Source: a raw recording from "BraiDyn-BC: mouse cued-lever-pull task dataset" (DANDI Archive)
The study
The dataset links wide-field calcium imaging of mouse dorsal cortex to behaviour while water-restricted, head-fixed mice learn over 15 sessions to pull a lever with the right forelimb within 1 s of a tone and hold it for water.

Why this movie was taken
It is one excerpt of many, not chosen for its content; training day 13 (125 of 146 trials rewarded), awake male, VGluT1-Cre::Ai162, 192 days old. GCaMP6s in excitatory neurons reports population calcium, not single cells, through intact skull. Olfactory bulbs top, visual cortex bottom, left hemisphere left. Left panel: blue-excited fluorescence, fixed contrast. Right panel: blue minus violet dF/F against each pixel's 25th percentile in the clip, -5.3% (black) to +33.7% (white); some blood-flow signal may remain on vessels. Runs 0-59.4 s, 199 frames, each averaging 9 raw frames (about 0.3 s), blurring faster events. No spatial scale. Tones with successful pulls: 3.9, 9.7, 16.3, 30.7, 46.8, 55.6 s; water: 4.4, 10.3, 16.8, 31.2, 47.3, 56.2 s. Pulls outside these trials: about 22.4, 26.3, 33.4, 37.0, 39.2, 42.8, 51.3 s. Licking and body movement were also logged.

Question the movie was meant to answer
Does activity across dorsal cortex change around tones, pulls, licks, water and other movements, and if so where and when?

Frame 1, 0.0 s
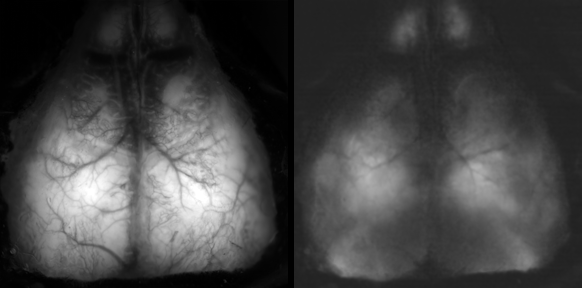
The excitatory neurons of this mouse's dorsal cortex carry GCaMP6s, which brightens when spiking and synaptic input let calcium into the cells. Each patch of signal therefore pools many cell bodies, dendrites and axons, and GCaMP6s's slow decay makes it outlast the spikes. From front to back lie the olfactory bulbs, frontal and motor cortex, limb and trunk somatosensory cortex with barrel cortex lateral to it, retrosplenial cortex along the midline and visual cortex. In other work, motor and somatosensory areas exchange signals during forelimb actions, callosal axons link the hemispheres, and spontaneous movement alone engages much of the cortex. The experiment asks how tone, right-forelimb pull, licking and water each recruit these areas in a trained animal.

About 4 s before the first tone, the cortex is already active but not uniformly so. Calcium is raised by about 18%, nearly symmetrically, over central somatosensory cortex, probably the limb and trunk areas and adjoining parietal cortex, with further signal in the olfactory bulbs and posterolateral cortex. Midline retrosplenial, medial visual and much of frontal cortex stay near baseline. The load sensor logs little body movement as the clip opens, so this is more likely the tail of an earlier movement, or spontaneous activity, than a movement under way. Sniffing may engage the bulbs, though this frame cannot show it. Resting fluorescence mainly maps indicator, illumination and blood absorption, so its bright areas are not necessarily the active ones.

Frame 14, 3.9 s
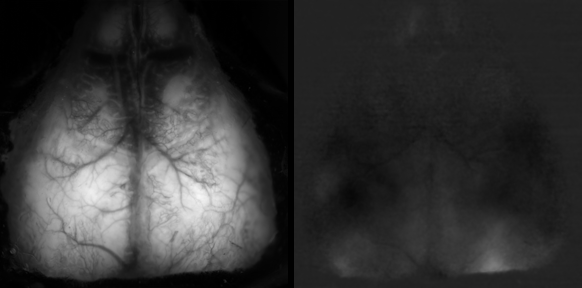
The cortex falls quiet before the first tone, as earlier activity fades area by area. Frontal and motor cortex drop first, and their lateral parts are below baseline by 1.2 s. Limb, trunk and parietal cortex fall steadily from about 18% and keep a weak bilateral signal until nearly 2.7 s, which GCaMP6s decay from a higher start largely explains. Lateral visual cortex differs: it holds near 11-12% until 1.2 s and then drops to about 3% by 1.8 s, so its excitatory drive probably did last longer. The olfactory bulbs fade by about 1.8 s. The load sensor logs little body movement throughout, so no new movement bout accounts for this order. The below-baseline patches fit reduced firing, though baseline here is each pixel's own lower quartile and leftover blood-volume signal could contribute.

At 3.3 s a new focus appears in posterior visual cortex, stronger on the right, with a brief spot in left lateral cortex, possibly barrel cortex. Both begin before the tone, so it cannot have caused them; spontaneous or visual input is more likely. At tone onset the visual focus persists, left somatosensory cortex has dipped, and no forelimb motor response is yet visible.

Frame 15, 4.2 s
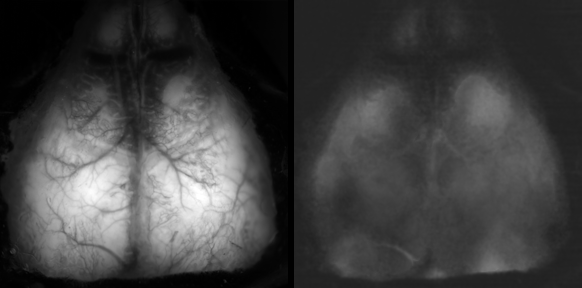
Frontal and motor cortex switch on within one frame of the tone, while the mouse is making the successful pull that earns water at 4.4 s. Excitatory neurons in both anterolateral motor fields, near baseline at 3.9 s, now carry the strongest new calcium rise, about 11-13%. A weaker rise spreads along lateral sensorimotor cortex and into the dipped somatosensory areas, while medial frontal cortex rises less. The visual focus that preceded the tone persists.

A right-forelimb command alone should favour left motor cortex, yet the response is bilateral and at least as strong on the right. Licking probably shares in it: the log puts the lever pull at 4.0 s and the first tongue contact at 4.1 s, before any water, and in other work anterolateral motor cortex supports planned licking. Posture may add to it, with callosal and thalamic loops probably linking the two sides. At 0.3 s per frame, tone, pull and this early licking cannot be separated, but reward is unlikely to have started the rise. The right focus's crisp edge matches a patch of brighter resting fluorescence, so it may not be a true areal border, and the newly outlined vessels probably reflect brain movement or blood flow.

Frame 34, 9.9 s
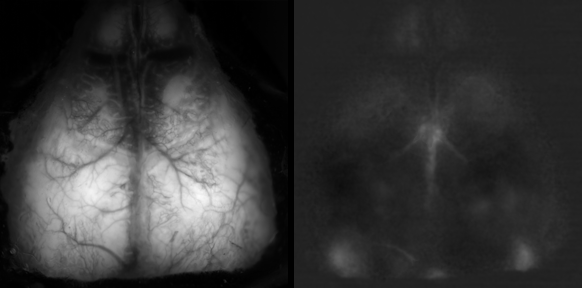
Reward delivery at 4.4 s is followed by activity that spreads from frontal motor fields through sensorimotor cortex, then retreats toward the back. By 5.1 s excitatory neurons across both hemispheres' motor, limb and trunk cortex are active, with lateral foci probably in face or barrel areas. By 6.0 s frontal calcium has halved while limb-trunk cortex stays near its peak of about 19%. The logged licks end at 5.4 s and the lever is released at 6.4 s, yet limb-trunk calcium halves only by about 8.4 s. The load sensor stays above twice its average from 4 to 8 s, so wider body movement probably sustains it better than licking does. The bulbs peak near 7.2 s, perhaps with sniffing, alongside a right posterolateral focus. By 9.0 s anterolateral sensorimotor cortex lies below baseline, through reduced firing or leftover blood signal.

Just after the second tone (9.7 s), frontal-motor calcium climbs weakly and bilaterally from that trough, resembling the first trial's early response. Compact foci in both lateral visual areas, first visible in the frame that spans the tone, strengthen too, but whether the tone evoked them is unclear. The midline signal, seen at 6.0 s and again now, branches along vessels, so brain movement or blood flow probably explains it better than medial cortical firing.

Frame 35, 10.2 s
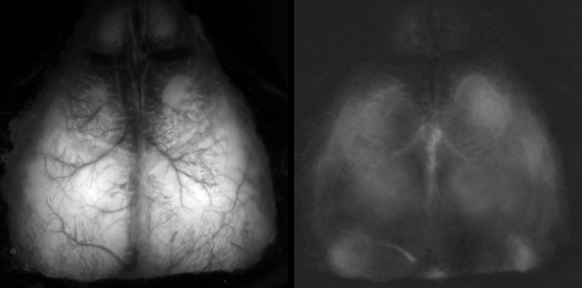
The mouse's dorsal cortex is now broadly engaged as the second pull nears completion, about 0.5 s after the tone and just before or around water at 10.3 s. The weak frontal-motor rise at 9.9 s has grown sharply in both hemispheres, strongest in right anterolateral motor cortex. Lateral sensorimotor cortex and the limb, trunk and parietal areas have left their trough together with it, while medial frontal and retrosplenial cortex lag.

The repeat of the first trial's bilateral pattern makes a task-locked response more likely than chance movement. Somatosensory neurons rise by about 8% at about reward time, but the log has both the lever pull and licking starting at 9.9 s. Forelimb feedback, tongue contact and shared motor-sensory drive are therefore all possible before the water arrives, although this 0.3 s average may include the first of it. The lack of left-sided dominance still argues against a pure right-forelimb command; posture and the licking already under way could make the response bilateral.

Both lateral visual foci broaden a little, yet they began before this surge and change far less than motor cortex, so visual cortex does not simply follow it.

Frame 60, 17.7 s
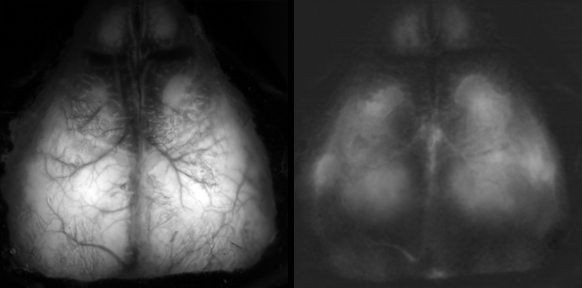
The second reward's sequence runs its course, and a third begins. About 1 s after water, drive in excitatory neurons has moved from frontal motor cortex into limb and trunk somatosensory cortex, strongest on the left, with bilateral lateral foci, probably in face or barrel areas, and active olfactory bulbs. The left bias fits right-forelimb feedback, but is absent at 17.7 s, at a similar delay after water. Frontal calcium again falls first. Limb-trunk cortex holds about 16% until the logged lever release and last lick (12.6 and 12.5 s), then sinks until the frontal and somatosensory network is nearly silent at 15.3 s.

Just after the third tone, a faint frontal-sensorimotor rise precedes water, and by 16.8 s it is clear although the first logged lick comes only at 17.0 s. Licking therefore did not start it. By 17.7 s, frontal motor fields, lateral foci, limb and trunk cortex and the bulbs are all strongly active, as licking, the held lever, posture and sensory feedback could together produce.

Paired visual foci accompany the second bout and sink below baseline by 14.4 s. A left-dominated focus then appears at 15.0 s, well before this tone, and fades by 17.4 s. Tone is therefore an unlikely trigger; visual input or a quieter behavioural state remains possible.

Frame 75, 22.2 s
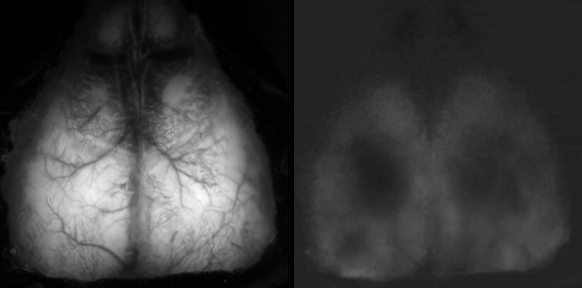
The third reward bout holds for about 2 s, collapses, then gives way to a different cortical pattern. Excitatory neurons in limb and trunk somatosensory cortex keep a 14-15% signal until 19.8 s while frontal motor calcium eases, again as if sensory feedback outlasts motor drive. By 20.7 s almost everything has dropped, the bulbs included, and by 21.6 s lateral sensorimotor cortex lies below baseline. Licking ended at 19.2 s in the log but the lever was held until 19.8 s, so the collapse follows the release more closely than the last lick. Feedback from the held forelimb or the bracing body is therefore a better candidate than licking for the shared drive.

From 21.6 s calcium creeps up along the midline, and at 22.2 s, without a tone, it rises weakly in frontal motor, retrosplenial, lateral and posterior visual cortex, sparing central limb and trunk cortex, most clearly on the left. This nearly inverts the reward pattern. It comes just before or around the start of the uncued pull (about 22.4 s), so the frontal part may be preparation, but the breadth fits a spontaneous wave or arousal shift equally well. Retrosplenial signal now flanks the midline broadly instead of tracing vessels, making a neuronal source likelier than in the earlier midline signal.

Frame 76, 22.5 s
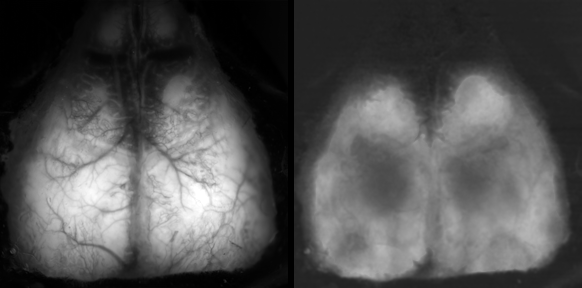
The excitatory network now surges across almost the whole dorsal cortex, around an uncued pull at about 22.4 s. The weak pattern of 22.2 s grows severalfold within one frame and keeps its shape. Both frontal motor fields are strongest at about 21%, and retrosplenial, lateral and posterior cortex reach roughly 14-20%. So fast a rise fits synchronous firing better than slower blood-volume change. Neither tone nor water is needed, since this trial has neither, though the log has one tongue contact at 22.6 s.

Frontal motor neurons again respond bilaterally. Limb and trunk cortex gains only 7-8% in both hemispheres and so becomes the trough. That gain is nonetheless as large as its first rise in the second rewarded trial, so these areas are outpaced by their neighbours, not bypassed, and forelimb feedback cannot be ruled out. The bulbs stay quiet. Because the pattern began before the surge and extends well beyond motor cortex, shared arousal or a spontaneous wave probably adds to any motor command. Brief cortex-wide events above 10% dF/F also occur as interictal-like activity in some GCaMP6 mouse lines (PMC5604087), a possibility this movie cannot exclude. Small patches in both lateral visual areas, near the sites of the earlier foci, now rise less than their surroundings, so visual cortex is not recruited uniformly.

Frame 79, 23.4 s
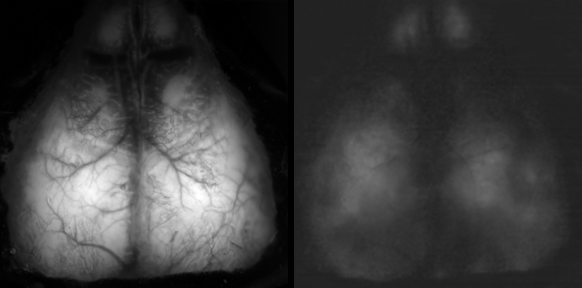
The brief cortex-wide burst around the uncued pull ends abruptly, leaving limb and trunk somatosensory cortex as the main active area. Frontal motor, retrosplenial and visual neurons lose most of their calcium signal by 23.1 s and are near baseline by 23.4 s. That is fast for GCaMP6s, so their firing probably stopped together soon after the pull, although blood-signal subtraction may sharpen the fall.

Limb and trunk cortex, the low point of the burst, rises slightly by 22.8 s and then holds near 10% in both hemispheres, reversing the pattern. Body feedback from the pull, logged at 22.4-22.7 s, could sustain it, but its bilateral spread implicates posture or whole-body movement as well as the right forelimb. The olfactory bulbs brighten from 22.8 s, perhaps with sniffing.

Rewarded pulls kept frontal cortex active for longer. There the lever was held and licking continued for a second or more, whereas here the log has a 0.3 s pull and a single tongue contact, so the quick frontal shutdown fits a movement that was simply brief.

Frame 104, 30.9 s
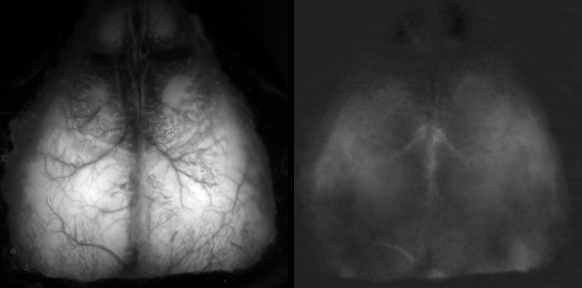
The excitatory network swings from a deep low to a posterior-led burst and back before the fourth tone. By 24.6 s almost all dorsal cortex is below baseline, most deeply frontal and lateral sensorimotor areas. Reduced firing after the last burst is likely, though baseline is only each area's lower quartile, and incompletely corrected blood signal, which peaks seconds after firing, could deepen the low.

At 25.8 s, about 0.5 s before an uncued pull, visual, posterolateral and retrosplenial cortex are strongly active, visual cortex near 27%, frontal cortex less so, while limb and trunk cortex stays low on both sides. The load sensor logs almost no body movement at this time. By 27.0 s, after the pull and its first tongue contacts (26.6-27.0 s), this reverses: visual cortex is quiet and frontal motor, lateral and limb areas are active. Limb areas peak slightly later than frontal ones, which fits feedback. The posterior surge cannot be feedback from that pull; arousal, visual input or a spontaneous wave is likelier.

Activity then dwindles, right limb cortex lingering at 28.5 s. At 30.9 s, just after the tone and before water, frontal and lateral sensorimotor cortex rises weakly on both sides, the fourth such early response, while the bulbs stay below baseline. The bright midline again follows vessels.

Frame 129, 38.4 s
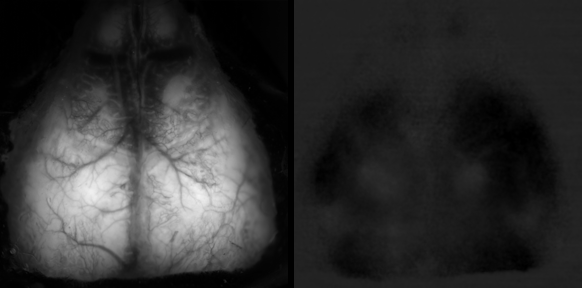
Water at 31.2 s recruits the same reward network for a fourth time, after which a visual-medial frontal burst replaces it. By 32.1 s, excitatory neurons in frontal motor, lateral and limb-trunk cortex are strongly active on both sides. At 33.3 s frontal drive is easing while limb-trunk cortex persists and the bulbs brighten. The 33.4 s pull then adds a signature of its own: frontal motor, right medial frontal and lateral cortex step up again by about 4-7% at 33.6 s while limb-trunk cortex does not. No lick is logged with it, so licking is not needed for a frontal-lateral response. By 34.8 s frontal and lateral sensorimotor cortex is below baseline.

At 36.0 s, 1 s before the next uncued pull, posterior visual cortex surges, and at 36.3 s the right side nears the top of the display range, about twice the left, with paired medial frontal patches, while limb cortex stays quiet. The burst is over by 36.9 s, before the pull. In other work medial frontal and visual areas are interconnected, so shared arousal or visual drive is plausible. After that pull (37.0-37.2 s) a smaller burst follows: at 37.5 s medial frontal, retrosplenial and posterolateral cortex reach about 8-12%, limb-trunk cortex about 7% and lateral motor fields only about 4%. Uncued pulls thus differ in how strongly they engage motor cortex. By 38.4 s visual and lateral sensorimotor areas are low, leaving faint limb-trunk spots.

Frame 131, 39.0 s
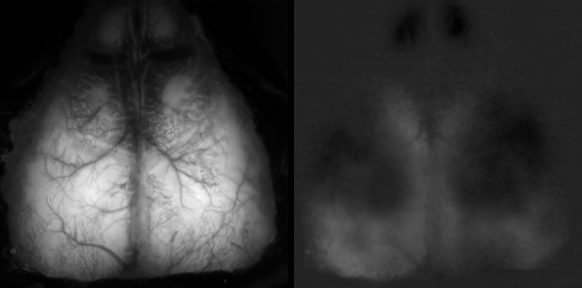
Excitatory neurons in visual, retrosplenial and medial frontal cortex switch on together just before the next uncued pull (about 39.2 s). Visual cortex is still low at 38.7 s, most deeply on the right, then rises above baseline in both hemispheres within one frame, more strongly on the left. Limb and trunk cortex does not join, and lateral sensorimotor cortex stays low. Such an abrupt, area-selective rise fits synchronous firing better than a blood-volume change.

A similar posterior-medial pattern came before the pulls near 22.4, 26.3 and 37.0 s, so chance seems less likely. However, its lead ranges from about 0.2 to 1 s, as expected if a shared arousal shift or spontaneous wave makes pulling likelier rather than commanding it. The medial frontal signal is stronger on the left, which could include right-forelimb preparation, though its spread along the midline argues for something broader.

Both olfactory bulbs have been falling since 37.5 s, before the cortex stirs, and reach a low about 4% below baseline as it rises. Their decline therefore is not triggered by this cortical onset; reduced sniffing could explain it, but breathing is not shown here.

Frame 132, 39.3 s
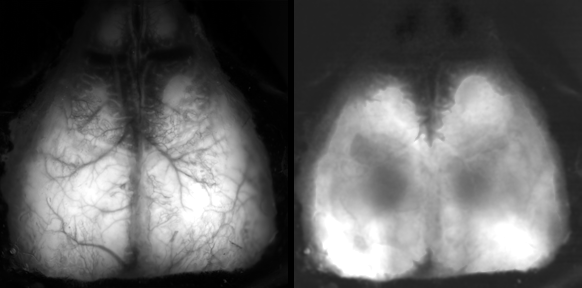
The excitatory network ignites across nearly the whole dorsal cortex around the uncued pull at 39.2 s. The weak posterior-medial pattern of 39.0 s grows severalfold within one frame. Both visual cortices reach the top of the display range, so their true peak may be higher, and raw fluorescence there brightens by more than 30%, so this is not merely a product of blood-signal subtraction. Frontal motor and retrosplenial neurons rise with them, and lateral sensorimotor cortex jumps out of its low. Such speed implies near-synchronous firing, through shared thalamic, callosal or arousal drive, or an interictal-like event of the kind known from some GCaMP6 lines (PMC5604087).

As at 22.5 s, limb and trunk cortex is the low point on both sides, and a small left anterolateral somatosensory patch rises less too. Limb-trunk cortex still gains about 10-12%, so it is recruited, only half as strongly as the average of cortex around it, and some forelimb feedback is possible. Here visual cortex exceeds frontal cortex, the reverse of 22.5 s, so similar pulls accompany differently weighted bursts. Neither the frontal symmetry nor the visual dominance fits a right-forelimb command alone, and no lick is logged. The bulbs, still low, stay outside the surge.

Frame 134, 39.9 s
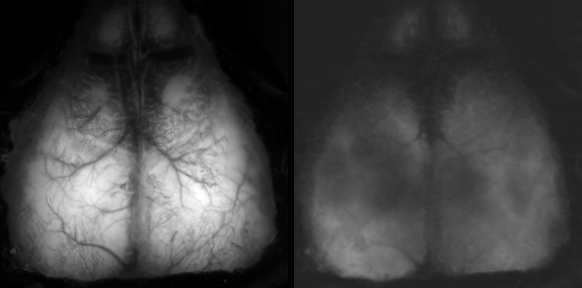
The excitatory network shuts down as synchronously as it ignited, leaving a modest residue about 0.7 s after the uncued pull. Visual cortex falls from the top of the display range to about 15% on the left and 11% on the right in two steps, with frontal motor and retrosplenial cortex falling alongside to about 4-6%. GCaMP6s decays slowly, so most of the burst's firing probably ended within about 0.3 s of its peak; rising blood volume, if incompletely corrected, could steepen the fall.

Limb and trunk cortex behaves differently at first: it holds its 10-12% through 39.6 s while its surroundings lose about a third, then drops to about 4-5% by 39.9 s and remains a low point in both hemispheres. After the 22.4 s pull it was still near 10% by this stage, so any body feedback is shorter here, in keeping with a logged pull too brief to have a duration. Left visual cortex and a left medial frontal strip linger, as does lateral sensorimotor cortex on the right.

The olfactory bulbs climb from below baseline to slightly above it as cortex falls, resembling 22.8 s and perhaps reflecting resumed sniffing.

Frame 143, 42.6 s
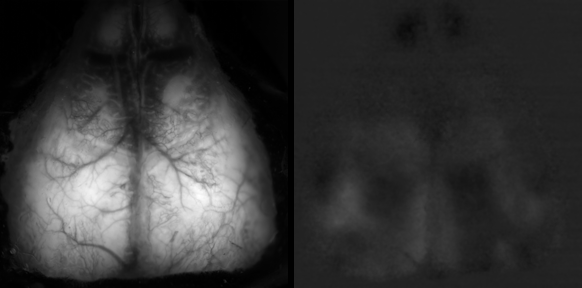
After the burst, the cortex goes through an ordered shutdown and a weak, selective rebound rather than returning evenly to rest. Frontal and lateral sensorimotor cortex falls deepest on both sides by 40.8 s, while medial visual and retrosplenial cortex keep a faint signal. By 41.4 s this has reversed: frontal motor fields and a left lateral focus, probably barrel cortex, are weakly active, while limb-trunk and visual cortex lie below baseline, most extensively on the right. So fast a switch suggests redistributed excitatory drive more than slow blood-volume change.

Retrosplenial and medial frontal cortex join on both sides by 42.0 s, retrosplenial reaching about 8% on the left, as the bulbs reach their low, perhaps with reduced sniffing. By 42.6 s, about 0.2 s before the next uncued pull, only faint retrosplenial and left lateral activity remains. Lateral visual cortex stays near or below baseline, so this pull is preceded by a weak medial rise that has already faded, without the visual surge seen before 39.2 s. That weakens the link between visual surges and pulls.

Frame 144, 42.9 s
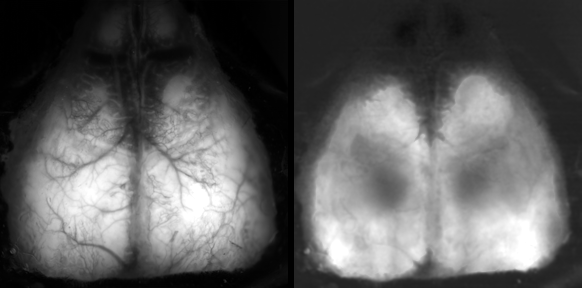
The excitatory network ignites across almost the whole dorsal cortex around the uncued pull at about 42.8 s, its third such burst after 22.5 and 39.3 s. Lateral visual and posterolateral cortex goes from near baseline to the top of the display range in one frame, more extensively on the right, as frontal motor and retrosplenial cortex rises strongly on both sides. Raw fluorescence also brightens posteriorly, by about 30%, so near-synchronous firing is likelier than a correction artefact.

Limb and trunk cortex again rises least, by about 10% where cortex as a whole gains about 19%, leaving a matched trough in each hemisphere, and the bulbs stay below baseline. This recurring layout suggests a shared thalamic, callosal or arousal drive that reaches limb areas more weakly; a stereotyped interictal-like event remains an alternative. The weak left lateral focus of 42.6 s does not become the peak, so a wave growing from it is not evident.

Visual cortex joins this burst without having led it, and 0.3 s averaging cannot order burst and pull. The one tongue contact in the log, at 43.0 s, comes too late to have started it.

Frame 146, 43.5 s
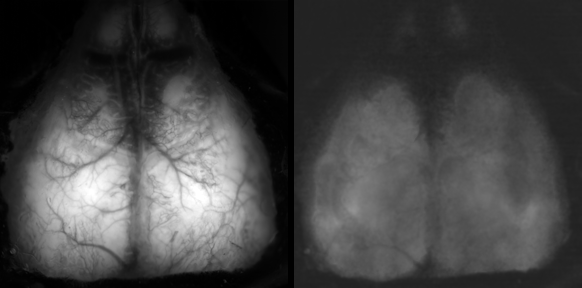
The burst collapses across the excitatory network within about 0.6 s, but limb and trunk cortex goes against the trend. Visual, posterolateral, frontal motor and retrosplenial neurons lose much of their calcium signal by 43.2 s and more by 43.5 s, too fast unless most firing stopped near the peak. Meanwhile the limb-trunk troughs fill in: both sides rise by about 3% by 43.2 s, the right more completely, and then lose less than their surroundings, leaving a nearly even signal of about 10%, well above baseline.

The same later course followed the other two bursts to different degrees: limb-trunk cortex also rose after 22.5 s and held level for one frame after 39.3 s. Its bilateral spread fits posture or whole-body movement after the pull, though a delayed spread of the burst is also possible.

Right lateral somatosensory cortex, probably barrel cortex, is now the low point, while posterolateral foci linger on both sides. The bulbs again climb from below baseline to slightly above it as cortex falls, as after the two earlier bursts, perhaps with resumed sniffing.

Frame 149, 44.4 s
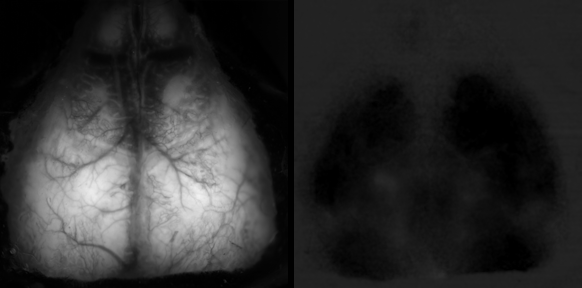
The excitatory network passes from burst to suppression area by area, and limb and trunk cortex is again among the last to let go. Right frontal motor cortex loses its calcium signal first, reaching about baseline by 43.8 s while the left hemisphere stays slightly active. By 44.1 s frontal and lateral sensorimotor cortex is below baseline on both sides, deepest on the right, leaving paired limb-trunk spots and faint posterolateral foci. By 44.4 s visual cortex has sunk too, and only a weak left limb-trunk spot stands out. That remnant could be right-forelimb feedback, but the earlier pairing again favours posture or body movement.

A similar trough came about 1.6 s after the 39.2 s pull, so suppression probably follows these bursts regularly. Blood signal may deepen it, yet posterolateral cortex, among the burst's strongest areas, falls later and less than frontal cortex, so blood alone is a poor explanation. The bulbs peak at 43.8 s and fade by 44.4 s, consistent with a brief sniffing bout.

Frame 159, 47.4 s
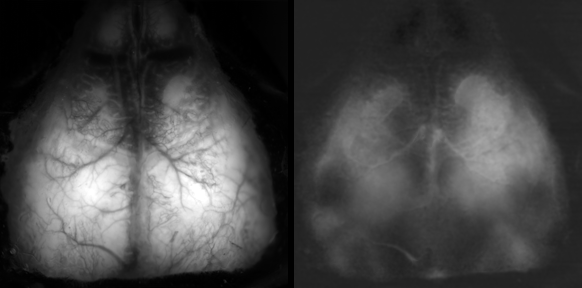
The excitatory network runs two opposite programmes in turn: a visual burst without a logged pull, then the task pattern around a fifth tone, pull and reward. At 45.0 s lateral visual neurons switch on in both hemispheres. By 45.3 s left visual cortex is near the top of the display range and the right clearly weaker, with a left medial strip anterior to retrosplenial cortex, while limb and trunk cortex and the bulbs stay low. The burst is fading by 45.9 s, leaving weak left visual, medial frontal and right lateral activity. No pull or lick is logged and the load sensor is near its minimum, so visual bursts need neither a pull nor large body movement; visual input or a spontaneous event is favoured over pull preparation.

At the tone (46.8 s) the cortex is nearly quiet. Frontal, lateral and limb-trunk cortex rise together at 47.1 s, and by 47.4 s, with water just delivered, they are active on both sides, most strongly on the right, while much of visual cortex stays quiet. Limb-trunk cortex reaches 11-16%, not much above its level in the uncued bursts. What separates the rewarded pull is that limb-trunk cortex matches frontal cortex instead of forming a trough beneath it, probably through forelimb and body feedback from a sustained pull. The bright midline and branching vessels probably reflect brain movement or blood flow.

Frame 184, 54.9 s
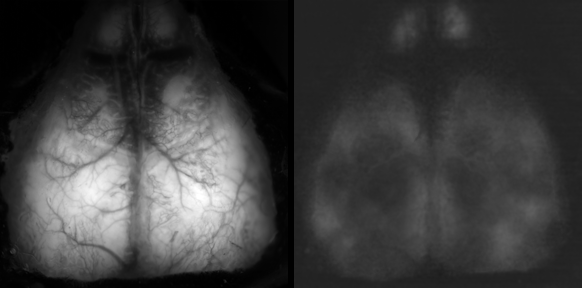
The fifth reward bout moves from motor to body-sensory cortex, then gives way to a burst around an uncued pull and a midline pattern before the next tone. At 48.6 s, 1.3 s after water, limb and trunk neurons on both sides have overtaken frontal motor cortex; they hold about 15% until the lever is released (49.2 s in the log) and by 49.8 s outlast it while visual cortex sinks below baseline. This fifth repeat strengthens the view that body feedback outlasts motor drive, and its symmetry favours posture over the right forelimb alone.

By 51.0 s, 0.3 s before an uncued pull, nearly all cortex is low, so no posterior surge leads this pull. A broad burst then accompanies it: by 51.6 s posterolateral and lateral cortex reach 11-14%, medial frontal cortex 8-10% and limb-trunk cortex 8-10%, while lateral visual cortex gains little. No lick is logged. As it fades, at 52.5 s, paired spots, probably in posterior trunk or parietal cortex, and posterolateral bands remain between low sensorimotor and visual areas.

By 53.7 s limb-trunk cortex is the trough and medial frontal cortex and the bulbs are active. Retrosplenial strips, medial frontal cortex and the bulbs all peak near 54.3 s, the bulbs at about 10%, and are easing by 54.9 s, before the tone. That suggests a spontaneous state shift, perhaps with sniffing.

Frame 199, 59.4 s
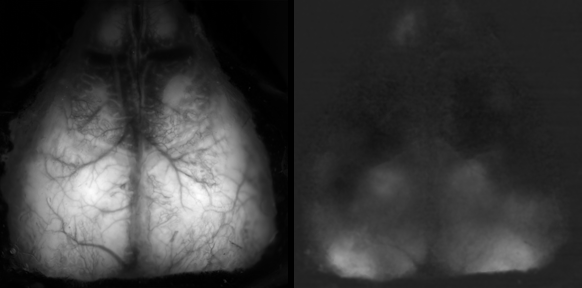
The sixth cued pull and reward sends activity from motor to body-sensory cortex once more, then visual cortex takes over. At 55.8 s, after the tone but before water, frontal and lateral sensorimotor neurons rise weakly on both sides, while limb-trunk and visual cortex lie near or below baseline and the bulbs fall quiet; the log has pull and licking both starting here. By 56.4 s, just after water, frontal motor cortex is strongest, especially on the right, and limb-trunk cortex has left its trough. Limb-trunk calcium has overtaken frontal by 57.3 s and reaches about 21% at 57.9 s, with the bulbs active again, then falls after the lever is released (58.2 s). This repeat supports a task-linked sequence of motor drive followed by body feedback, though averaged frames cannot separate tone from pull.

At 58.5 s, just after the release, visual cortex brightens in both hemispheres, first slightly more on the left, and by 58.8 s it is near 14%. By 59.4 s both visual areas dominate while frontal and lateral sensorimotor cortex is near or below baseline and paired limb-trunk spots linger. With no tone or new pull nearby, visual input or a state shift as the hold ends is likelier.

